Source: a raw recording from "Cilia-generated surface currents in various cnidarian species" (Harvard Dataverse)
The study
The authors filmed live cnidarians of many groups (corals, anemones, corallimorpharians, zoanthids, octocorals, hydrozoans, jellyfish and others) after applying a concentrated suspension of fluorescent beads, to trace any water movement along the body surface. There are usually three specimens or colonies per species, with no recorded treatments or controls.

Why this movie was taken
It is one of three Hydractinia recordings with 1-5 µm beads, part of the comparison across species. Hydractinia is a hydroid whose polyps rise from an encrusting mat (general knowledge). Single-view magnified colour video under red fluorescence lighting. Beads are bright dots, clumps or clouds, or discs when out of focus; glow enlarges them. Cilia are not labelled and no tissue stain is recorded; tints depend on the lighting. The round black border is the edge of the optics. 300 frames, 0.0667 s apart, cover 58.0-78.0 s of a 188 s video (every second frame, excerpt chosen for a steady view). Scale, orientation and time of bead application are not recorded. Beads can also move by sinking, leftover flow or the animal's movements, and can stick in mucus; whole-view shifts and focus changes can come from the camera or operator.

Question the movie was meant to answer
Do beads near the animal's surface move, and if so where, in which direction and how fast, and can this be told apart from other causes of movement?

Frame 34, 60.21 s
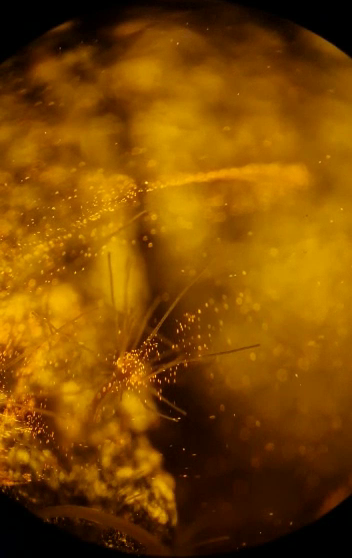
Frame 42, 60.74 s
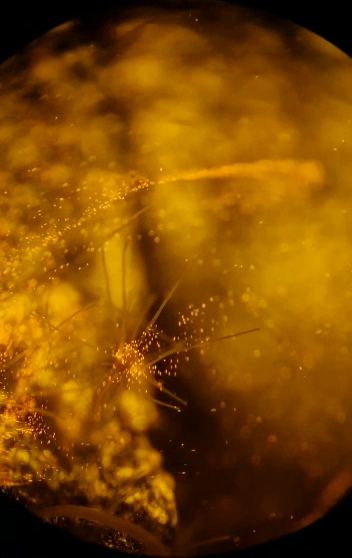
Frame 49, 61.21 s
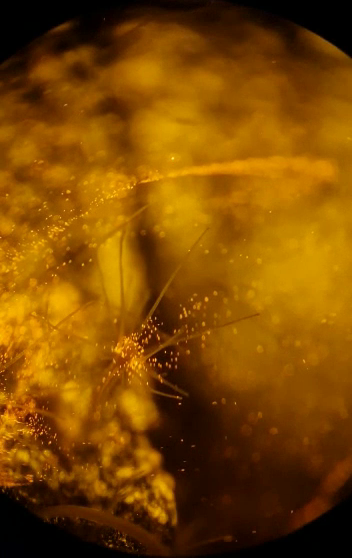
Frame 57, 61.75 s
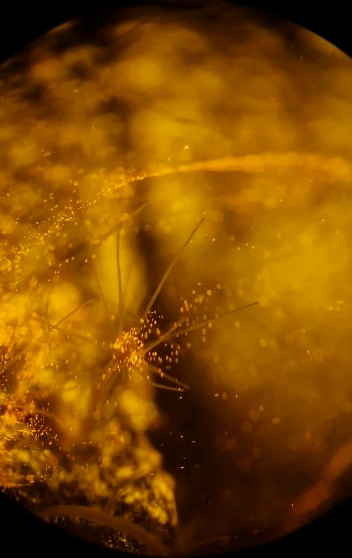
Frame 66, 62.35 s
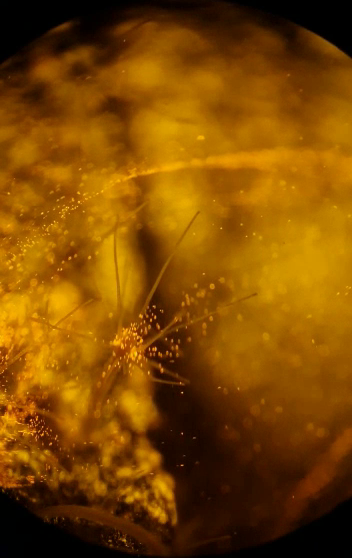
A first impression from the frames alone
The polyp's rise looks like a sudden release followed by damped recoil. Frames and notes: the head is almost still until about 59.9 s, reaches top speed within about 0.3 s, then slows smoothly for several seconds to a new raised, tilted posture that it keeps. The mat stays still and the distant stream does not change with it. Established: a compliant body released in a viscous setting moves fastest at first and relaxes smoothly. Inference: the time course suggests release of stored elastic energy, such as a bent stalk freed from muscle tone, or a tentacle or mucus tether letting go. Brief muscle contraction or a local water impulse remains possible. A catch-and-release posture change would be an interesting way for a hydroid polyp to re-erect.

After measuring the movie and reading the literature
Hydroid polyp suddenly rises and its stalk lengthens
One bent feeding polyp suddenly rose and then slowed over several seconds while its stalk appeared about a third longer; it looks like an ordinary change of posture by the animal, and whether a spring-like recoil helped was not tested.

What cannot be tested comes first. No relaxed polyp, bend-and-release trial, second view or muscle signal is available, so the force behind this movement is not identified.

What is seen: one polyp sits bent and nearly still, begins to rise at frame 30-31, reaches 90% of top speed in about 0.35 s, peaks near frame 39 and slows for several seconds. It gains about 45 pixels by the end and keeps the posture. The mat hardly moves and no splice is visible.

The stalk also looks longer: +34% in projection, all four segments. The figure survives three tracking windows, and head beads spread only about 3% per axis, so magnification did not make it. Projection still could: a stalk tilting into the image plane would look longer, and bead sharpness hints at some depth change. Beads sliding in mucus are untested. Excerpting could hide what bent the polyp, since only two seconds before the rise are available.

Is it a sudden release? An instant release misses the early motion. A lagged relaxation fits to about 0.1 pixel, and so does a smooth sigmoid. The curve cannot tell spring from muscle. The near-exponential decay and the lack of a long plateau favour passive return. A known repertoire of bending and lengthening (PMC12464821) favours an ordinary posture change by the animal, which I prefer at about 55%, with mainly passive return at about 22%.

Water pushing the polyp is unlikely but not excluded. Head beads speed up more than neighbours, and farther right beads respond later. Yet the upper stream was already quickening before onset and low free beads began at about the same time; bead depth is unknown.

Repeats: 2 of 5 tracked heads across three specimens moved suddenly. The second, in specimen 1, differs: it swings about ten degrees, then lengthens about 19% with a second speed plateau. Lengthening therefore appears in 2 of 2 events and a sustained plateau in 1 of 2. Movement there was centred on the polyp, but too few free beads exist to test whether water led. Specimen 3's head shows no such event.

The practical point for the bead study is limited to this event: water-borne beads near the head changed speed during the rise, so their motion then should not be read as ciliary flow. The source paper reports no hydrozoan surface currents and, in the passages read, does not describe this (PMC13111671). What remains new is a time course of one rise and one comparable event.

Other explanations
(1) Mainly passive elastic return after the polyp drops its own muscle tone: about 22%. For: near-exponential decay. Against: a Hill curve fits as well (rms 0.110); tau shifts from 1.32 to 1.60 s with fit window and slow rise continues to frame 300. Elastic return of a shortened body could also lengthen it, so lengthening does not exclude this. (2) Water impulse: about 10%. Against: upward speed of head beads goes from 0.03 to 1.06 px/frame in frames 29-35, nearby beads 0.18 to 0.75, farther right beads 0.33 to 0.55. For, or unresolved: upper stream beads were already speeding up before onset (0.52 at frame 25, 0.70 at 27, 0.96 at 41) and fell back by frame 50; low free beads start to rise at about the same frames as the head (0.16 at 30, 0.37 at 32); left-edge beads slow in frames 30-37. Depth of the beads is unknown, so 'same depth' could not be tested. In specimen 1, spots within 25 px moved 12.4 px, 50-80 px 2.1 px, 80-120 px 0.3 px by frame 201, and beyond that 0.14 px: local, but too few free beads to test water-first, and one right-hand bead shifted about 1.5 px with it. (3) Tether of tentacle or mucus letting go: about 8%. No break seen in frames 24-44; instant release at frame 30 fits poorly (rms 0.78 px) and a free-onset release misses early motion (0.43 px over frames 29-42). A slow peel or an out-of-focus tether is not excluded. (4) Camera, splice, or stalk beads sliding in mucus giving false stretch: about 5%; camera and splice tested against, sliding untested.

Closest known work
Nearest: PMC12464821 (opened by keyword), Hydractinia feeding polyps lengthen and bend with 'the head and tentacles bend downwards to one side'. Same animal, polyp type and behaviours; no time course found. Left as new: only a time course of one rise plus one comparable event, with bead-carrying water moving alongside. PMC10396340 (opened): Hydra contractions lasting a few seconds, stepwise; shortening, not rising. PMC7452734 (opened): Hydra contraction and elongation by coordinating two muscle layers; different animal, no recoil kinetics found. PMC4659590 (opened): Podocoryna polyps contract with KCl; different movement. PMC13111671 (source, opened): no mention found.

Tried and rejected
Phase correlation failed in this installation; replaced by Lucas-Kanade. Ramp (rms 1.49), minimum jerk (1.01), Gompertz (0.62) fit badly; double exponential degenerate; a gamma-shaped smooth active pulse fitted worse than the lagged relaxation (0.166 against 0.115 px), which counts against that particular active model. AIC not relied on: residual autocorrelation about 0.8. A 1-px mat shift in chained tracking was not supported by direct tracking. In specimen 1, patches on a dark stick, a yellow background spot (about 5 px) and a neighbouring tentacle (about 8 px) also moved with the polyp; the stick tip looks static by eye and overlap by the polyp's tentacles is the likely reason, but the row profile did not settle it. Some distant spots also registered large shifts (15% beyond 120 px exceeded 1.5 px), unclassified. Specimen 1's two left heads showed no jump (maxima 2.8 and 3.2 px/s at other times). Correction to my first draft: 'a similar two-step move' was wrong for the main event, which has a single peak, and the claim that lengthening argues against recoil was too strong.

